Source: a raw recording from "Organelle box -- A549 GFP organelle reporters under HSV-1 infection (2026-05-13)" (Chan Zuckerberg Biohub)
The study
Live A549 human lung adenocarcinoma cells, each well carrying one GFP-tagged organelle marker, are filmed uninfected or infected with mCherry-tagged herpes simplex virus 1 (HSV-1) at MOI 3. The collection allows organelles to be compared with and without infection.

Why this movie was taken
It is one field of the uninfected control (well A4), one of 9 control fields with this marker; 15 infected fields come from well B4. Four panels show the same field. Top left: GFP-tagged VPS35, marking retromer / endosomes, as a maximum projection that may not span the cells' whole depth. Top right: label-free phase, reconstructed from brightfield, one plane. Bottom left: the virus's mCherry channel, one plane; no virus was added to this well. Bottom right: Hoechst (DNA), one plane. There are 8 spinning-disk confocal frames, 3 h apart, at 0 to 21 h after virus was added to the infected wells. Scale 0.352 µm per pixel. Fluorescence is shown at fixed contrast with gamma 0.7, and the brightest parts can saturate. Bleaching, drift and focus are uncorrected. Cells can move, divide or detach unseen between frames. Fields of one well may overlap and are not independent replicates. The field was not chosen for what it shows and may be uneventful.

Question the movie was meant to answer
Without virus, do the VPS35 signal, the cells and their nuclei change over 21 h, and if so, how?

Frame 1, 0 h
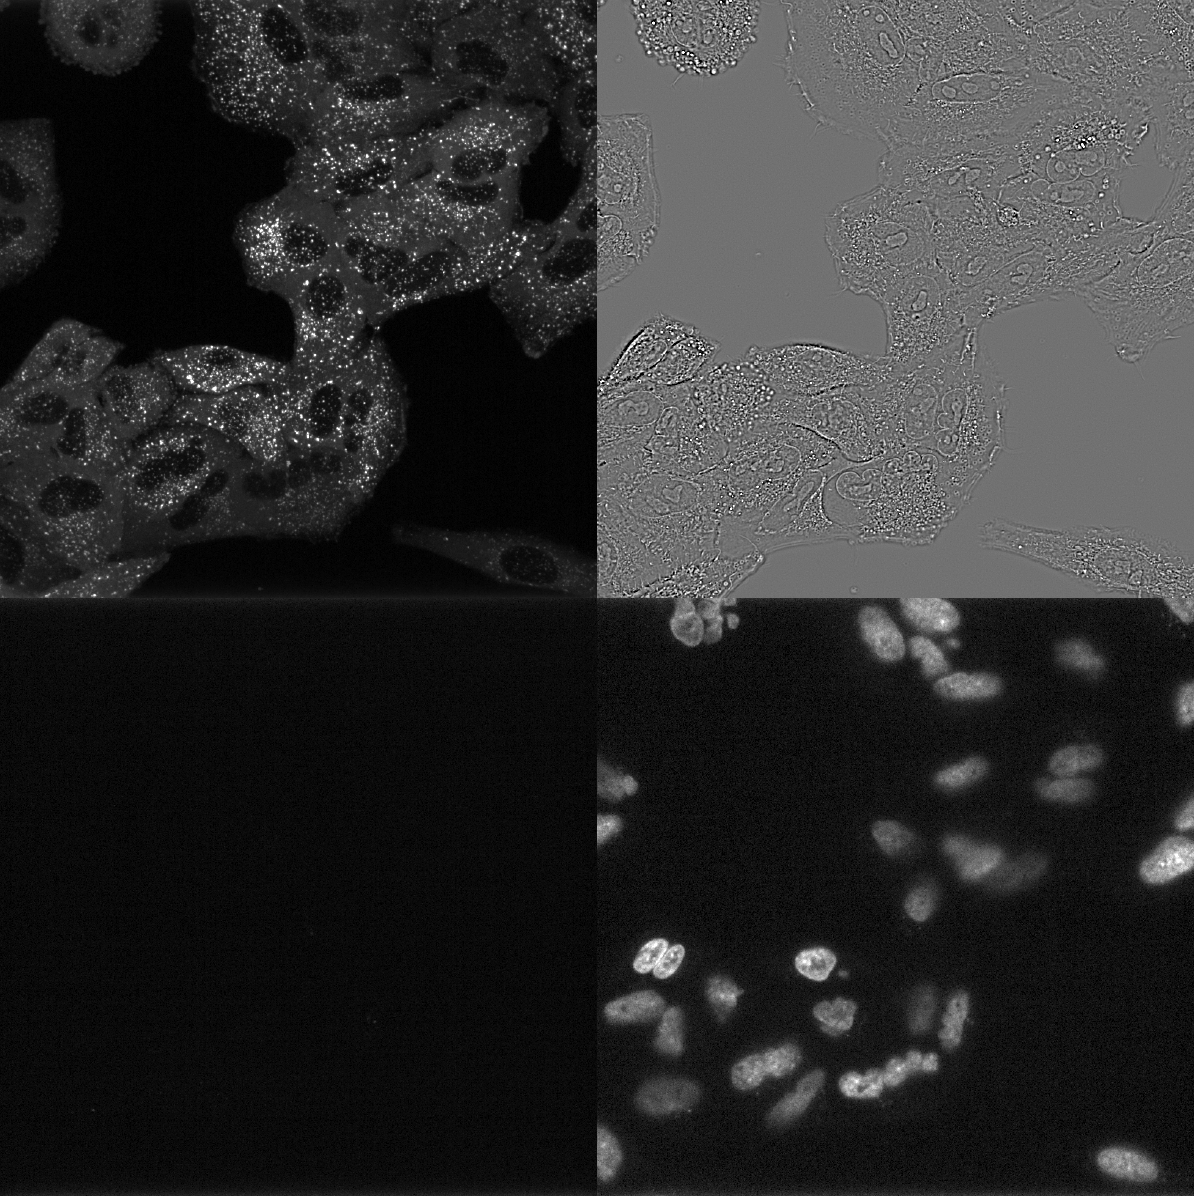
These A549 cells grow as flat epithelial islands with bare substrate between them, and most of the field is healthy interphase. The upper and lower islands are already linked by a narrow neck of cells, about 30 µm across, which divides the bare substrate into two large gaps. VPS35 is the core subunit of retromer, which is known to cycle between the cytosol and endosomes, where it helps sort receptors and transporters away from lysosomes, back to the Golgi or plasma membrane. Both pools are visible here: a diffuse cytosolic haze that largely spares the nuclei, and many bright puncta that are probably retromer-coated endosomes. In several cells the puncta crowd beside the nucleus, while in others they are scattered or faint against the haze, so the cells differ in tagged-protein level, recruitment, or both.

The nuclei are varied before any treatment could matter. Most are smooth ovals, but some are lobed or beaded, with small DNA bodies nearby that look like micronuclei. Faulty mitosis, common in cancer lines, is a likely cause; the multilobed nucleus in the rounded, granular cell at the island-free edge could instead signal stress or early death. Two small, bright, adjoining nuclei in a compact, refractile pair are probably recent daughters. The mCherry channel is essentially dark, as expected without virus. The series now tests how far growth, movement and time alone alter retromer and nuclei.

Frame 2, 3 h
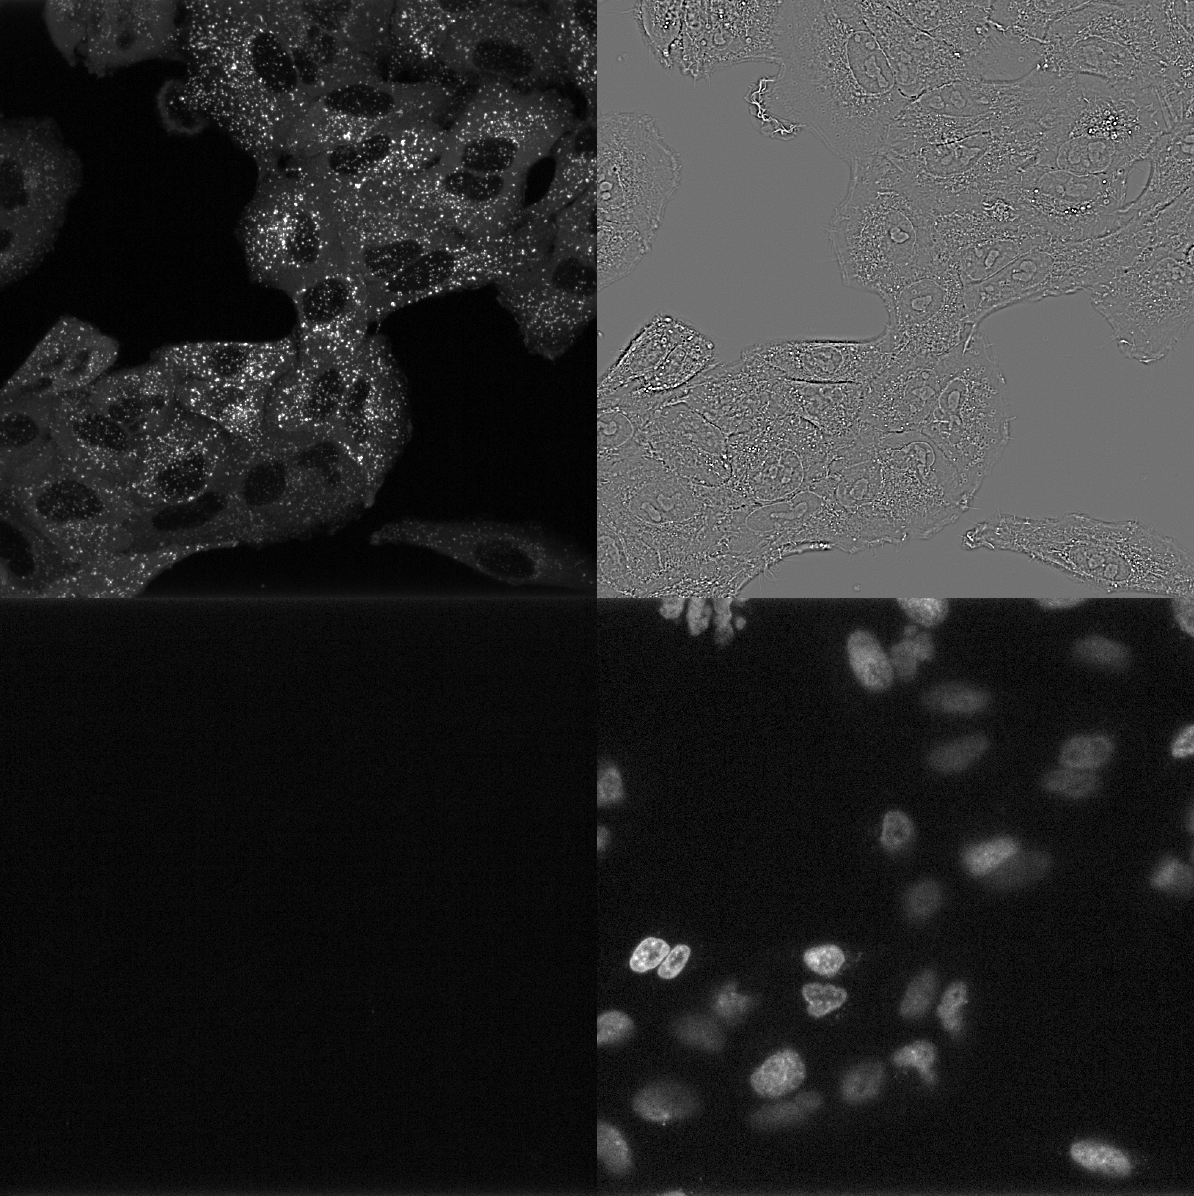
The epithelial islands are spreading: cells at their margins push onto bare substrate, and one edge cell of the upper island carries a strongly ruffled lamellipodium. The rounded, granular cell has flattened against its neighbour, its beaded rim has smoothed and most of its coarse granules have gone, though some remain, while its nucleus stays multilobed. That argues against the early death I suggested; recovery from plating or handling is one possible cause.

Nuclei in the lower island have rounded up. The beaded chain of lobes in one VPS35-poor cell now forms two separate bodies, one a smooth oval, and a neighbouring constricted nucleus is rounder. Nuclear outlines in phase and the dark nuclear voids in the VPS35 haze change in the same way, so this is not only softer Hoechst focus. Some lobing was therefore reversible deformation, probably relieved as the cells spread. The dimmer Hoechst signal could be focus or bleaching, so it does not show a DNA change.

The compact pair with bright nuclei has barely spread, which weakens my "recent daughters" reading, since daughters usually flatten sooner. VPS35 remains punctate, including the juxtanuclear cluster in an edge cell, so spreading caused no obvious loss of retromer from its probable endosomes. mCherry stays dark.

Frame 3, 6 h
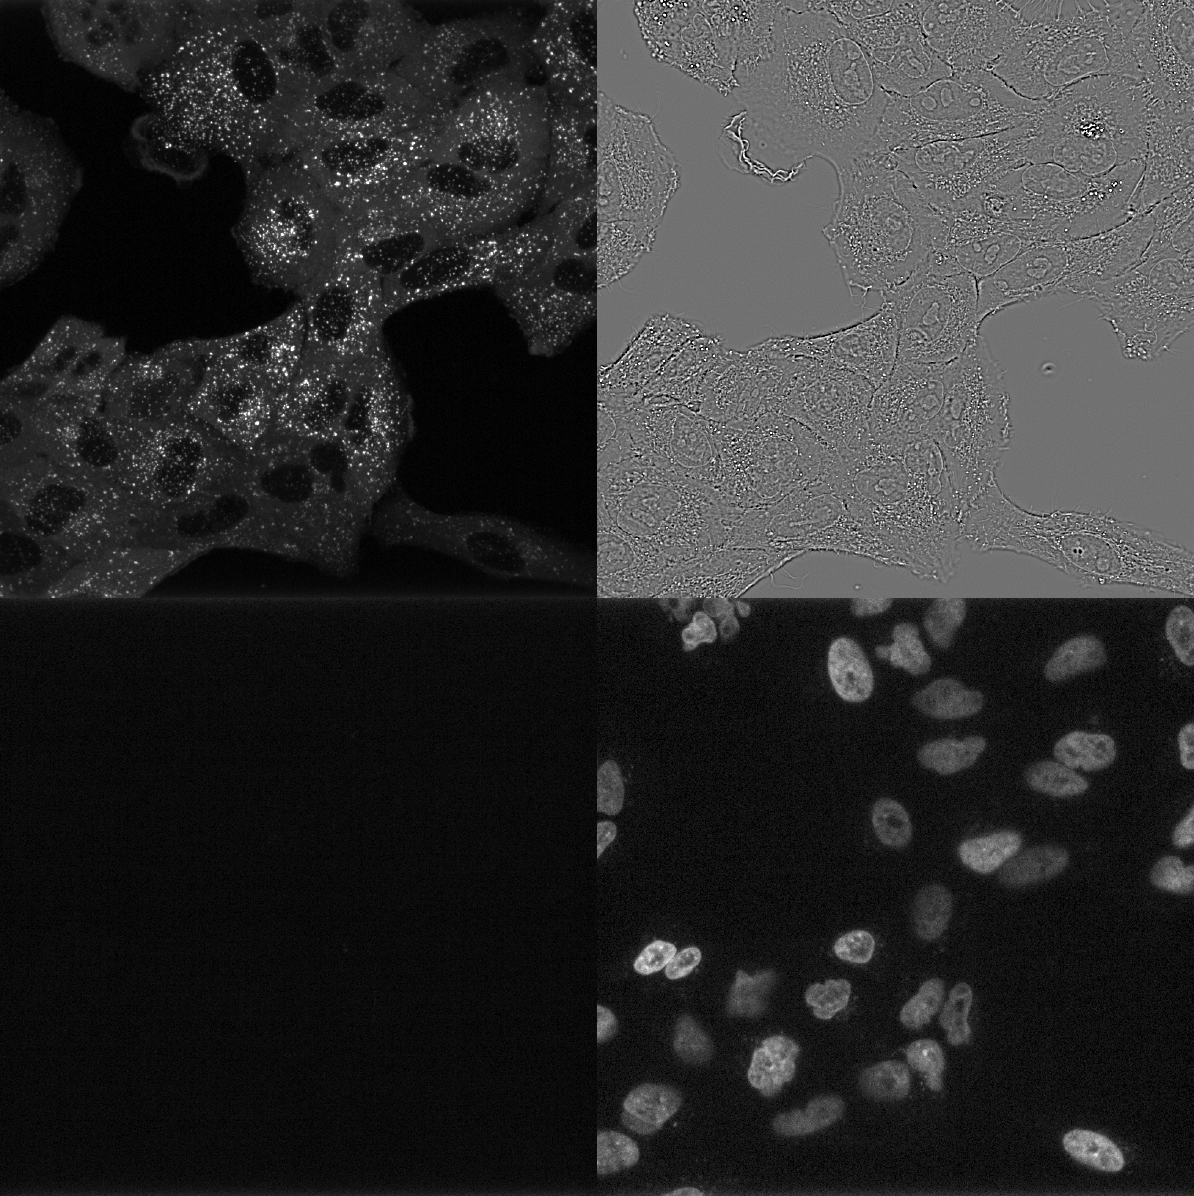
The islands keep spreading, and the neck of cells that already linked them has widened from about 30 to 40 µm. The ruffling edge cell has pushed its lamellipodium further onto bare substrate. Cells in the lower island have moved up into the notch beside the neck, turning its edge into a smoother concave border. The elongated outlying cell now appears to touch the lower island. Actin-driven protrusion and new cell contacts probably underlie this.

In the ruffling cell, VPS35 puncta fill the cytoplasm around and ahead of the nucleus but are sparse in the advancing lamella, and the juxtanuclear cluster in the edge cell below it persists. Endosomes probably stay with the perinuclear microtubule network while the thin front extends, so this looks like redistribution with cell shape rather than loss of retromer.

Sharper Hoechst shows several folded and scalloped nuclei in the lower island, so not every nucleus has smoothed. The former beaded chain is still a smooth oval and a comma-shaped body within one VPS35-poor cell with no boundary visible between them, so that cell is probably binucleate. The compact pair keeps its small, bright nuclei. I see no mitotic figures, and mCherry stays dark.

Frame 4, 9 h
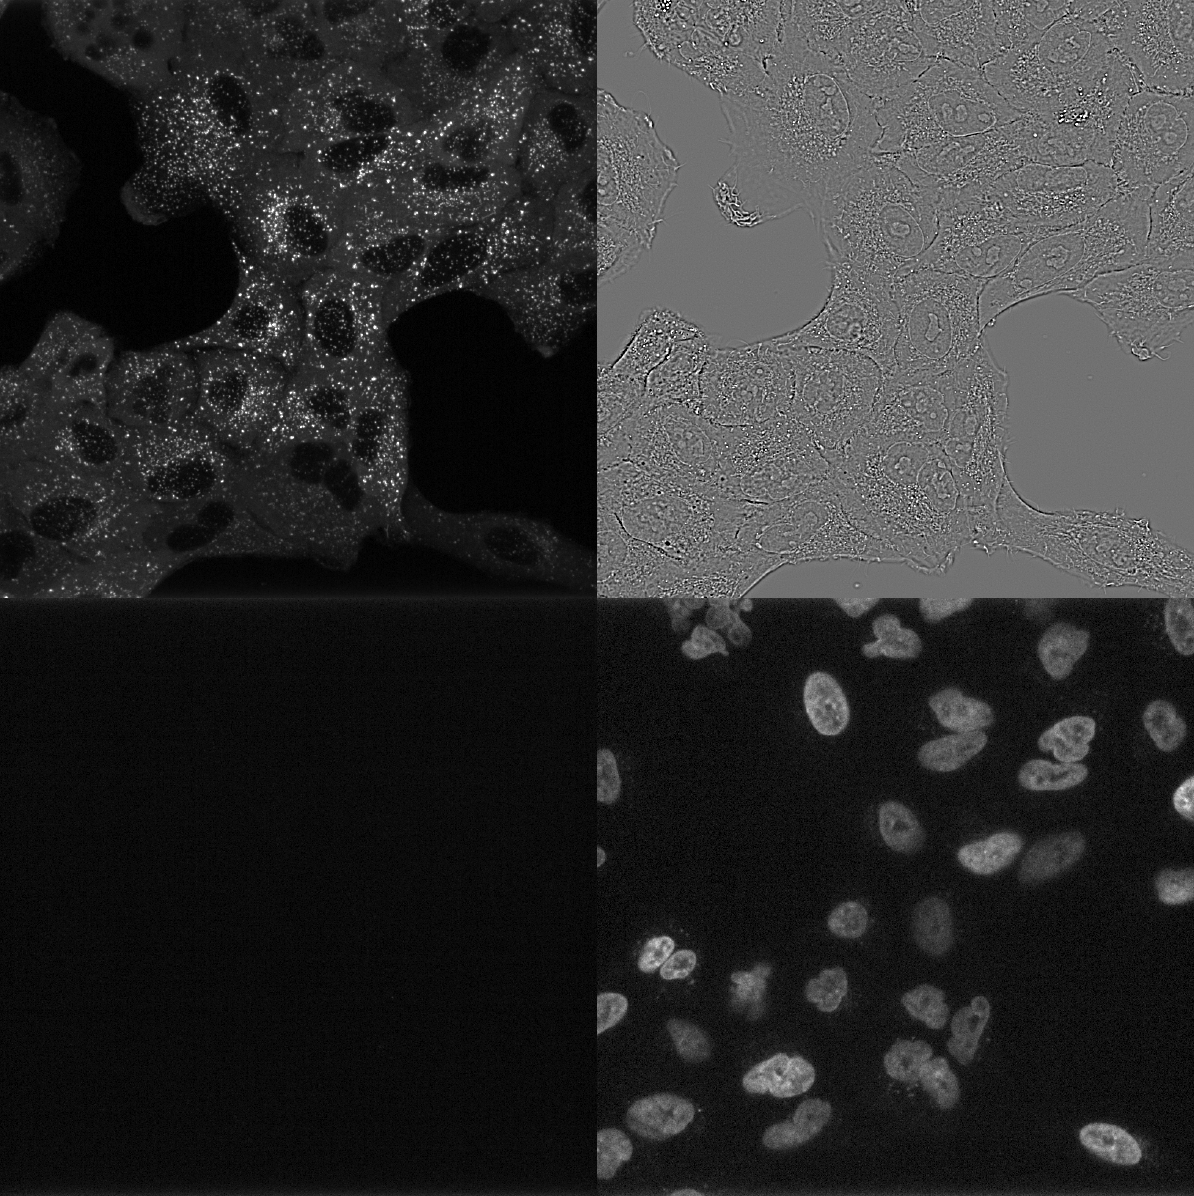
The ruffling edge cell keeps advancing, but along a narrower front: its long ruffle has gathered into a compact, densely folded knob beside a broad, smooth lamella, and the leading margin lies roughly 16 µm further into the gap than at 6 h. Its nucleus has moved the same way. Small, dim VPS35 puncta now lie in the lobe behind the knob, still less densely than around the nucleus, where the bright ones remain. Endosomes are probably entering the front gradually, which supports redistribution rather than loss of retromer. The edge cell below keeps its juxtanuclear cluster.

The neck between the islands has broadened, and its border is now a smooth arc continuous across neighbouring cells, as is the junction with the outlying cell. Shared contractile tension, perhaps from actomyosin cables, could produce this.

Nuclei remain plastic: one scalloped nucleus has lengthened into a bilobed form, another has become more folded, and two touching nuclei have shifted around each other. Squeezing and cytoskeletal pulling could explain this without division, though some of it may be a changed optical slice. The compact pair persists. I see no mitotic figures, and mCherry stays dark.

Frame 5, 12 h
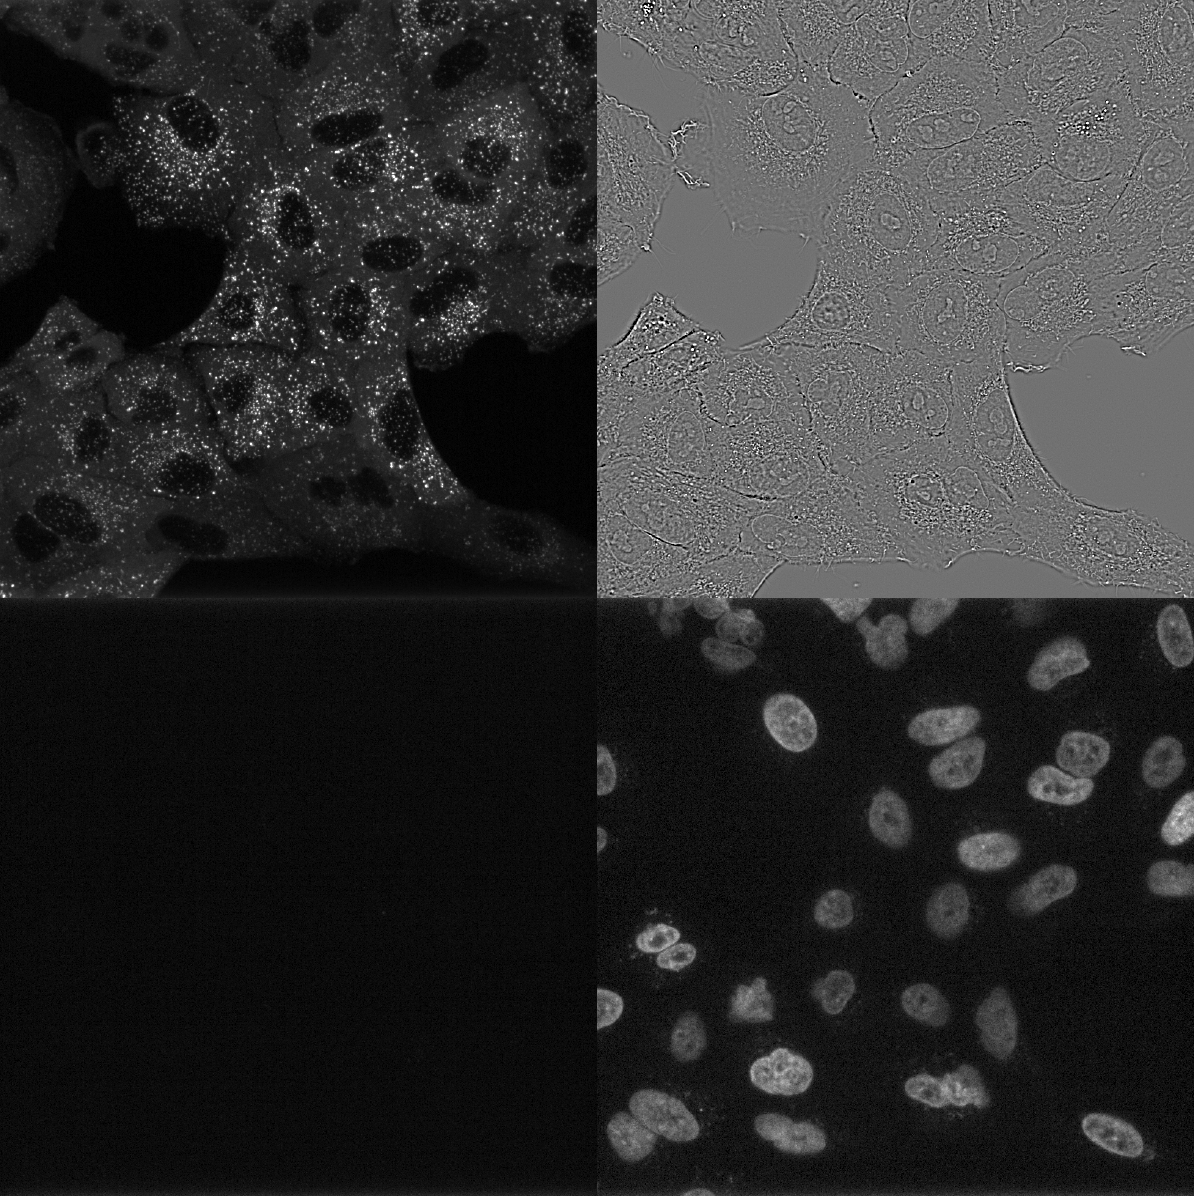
Protrusion continues along the island margins. The ruffling edge cell has broadened on the substrate with its nucleus further toward the gap, and a ruffled, puncta-poor lobe now presses against the neighbouring island, itself spreading toward it. The lobe probably belongs to the edge cell, because fine VPS35 puncta trail into it from that cell; it has replaced the knob lower on the margin, so the cell seems to have moved its ruffling to another part of its edge. The gap is nearly bridged here. VPS35 puncta still gather around the edge cell's nucleus and thin out toward its front.

On the opposite side, a cell with a juxtanuclear VPS35 cluster has pushed a ruffled front into the bare notch. Below it, the border stays a smooth concave arc reaching the former outlier, as expected if protrusion and contractile tension share one margin.

Several lobed nuclei now look rounder: the lengthened bilobed one is compact again, and a constricted one beside the notch is a broad spindle. Reversible cytoskeletal squeezing fits, though optical slice contributes. One nucleus stays folded, the compact pair persists, I see no mitotic figures, and mCherry stays dark.

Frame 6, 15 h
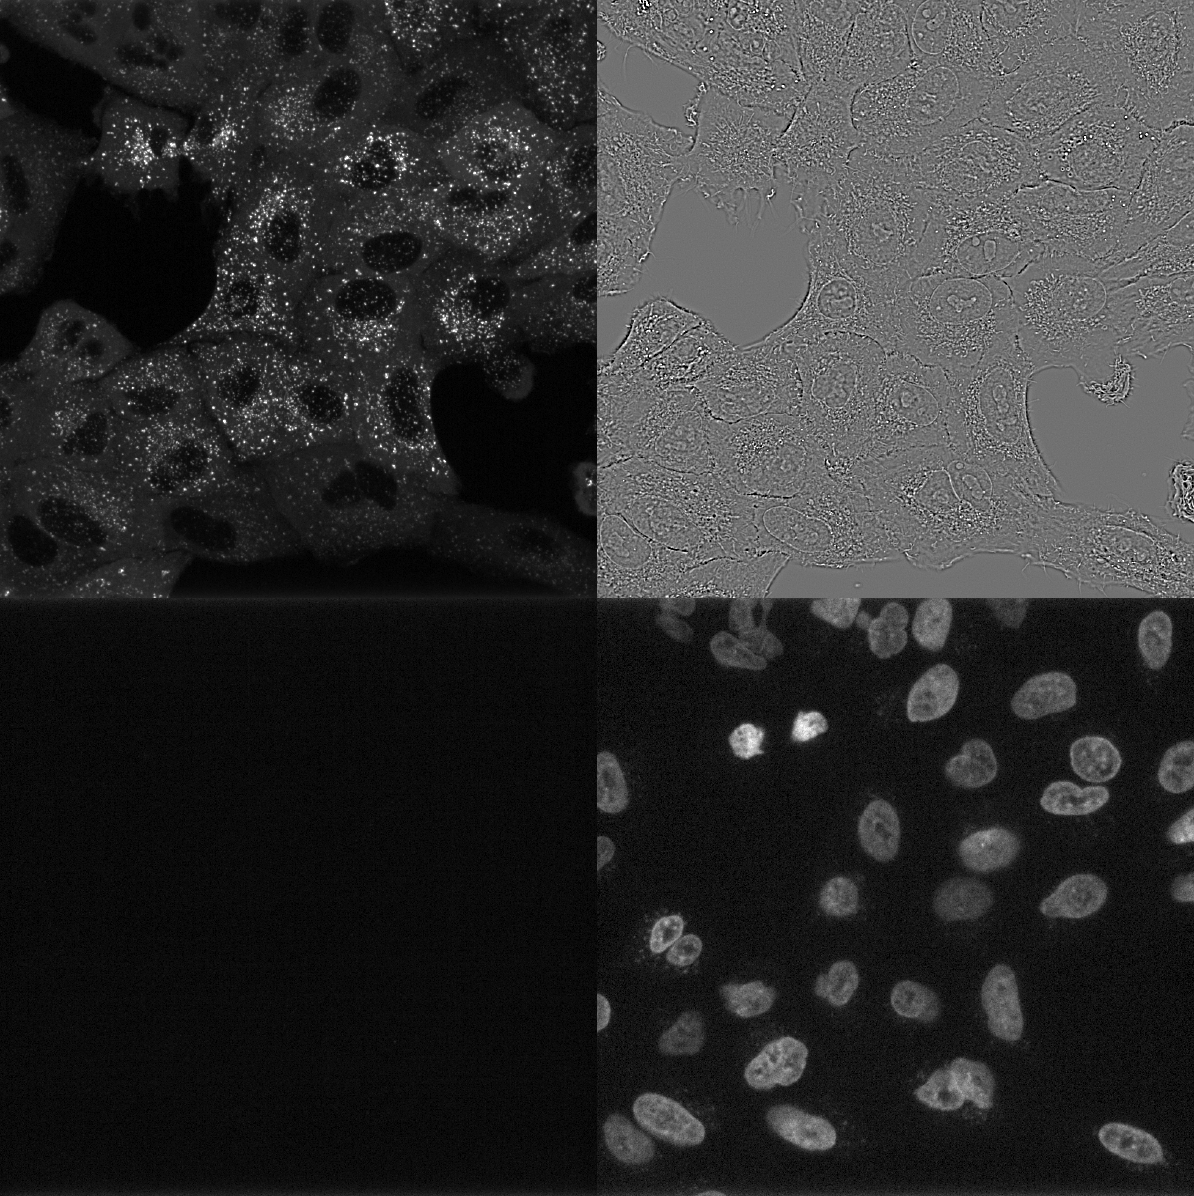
The ruffling edge cell has divided, the first division caught in this field. Its single oval nucleus is replaced by two small, bright, similarly sized DNA masses, about 23 µm apart, each in its own granular cell, with what looks like a boundary between them. Their compact, ragged chromatin suggests late telophase or very early G1. Two separate, intact cell bodies argue against apoptotic fragmentation. Fine spikes along the free border are probably retraction fibres, left as the mother rounded and the daughters respread.

Both daughters inherited VPS35 puncta. The main cluster in each lies on the side of the DNA facing away from its sister, with smaller groups flanking the shared boundary. That layout fits endosomes gathered near the old spindle poles, probably around the centrosomes, with a minority toward the intercellular bridge. In other cells, Rab11 recycling endosomes traffic into the furrow and midbody (PMC3310825). The mother's puncta were spread more widely around her nucleus, so endosomes probably regrouped during division; smaller, thicker cells would also concentrate them in projection.

The compact pair still has smooth, small nuclei after 15 h, further weakening the "recent daughters" reading. At the opposite notch, the clustered-VPS35 cell has a narrow protrusion ending in a ruffled, puncta-poor knob. mCherry stays dark.

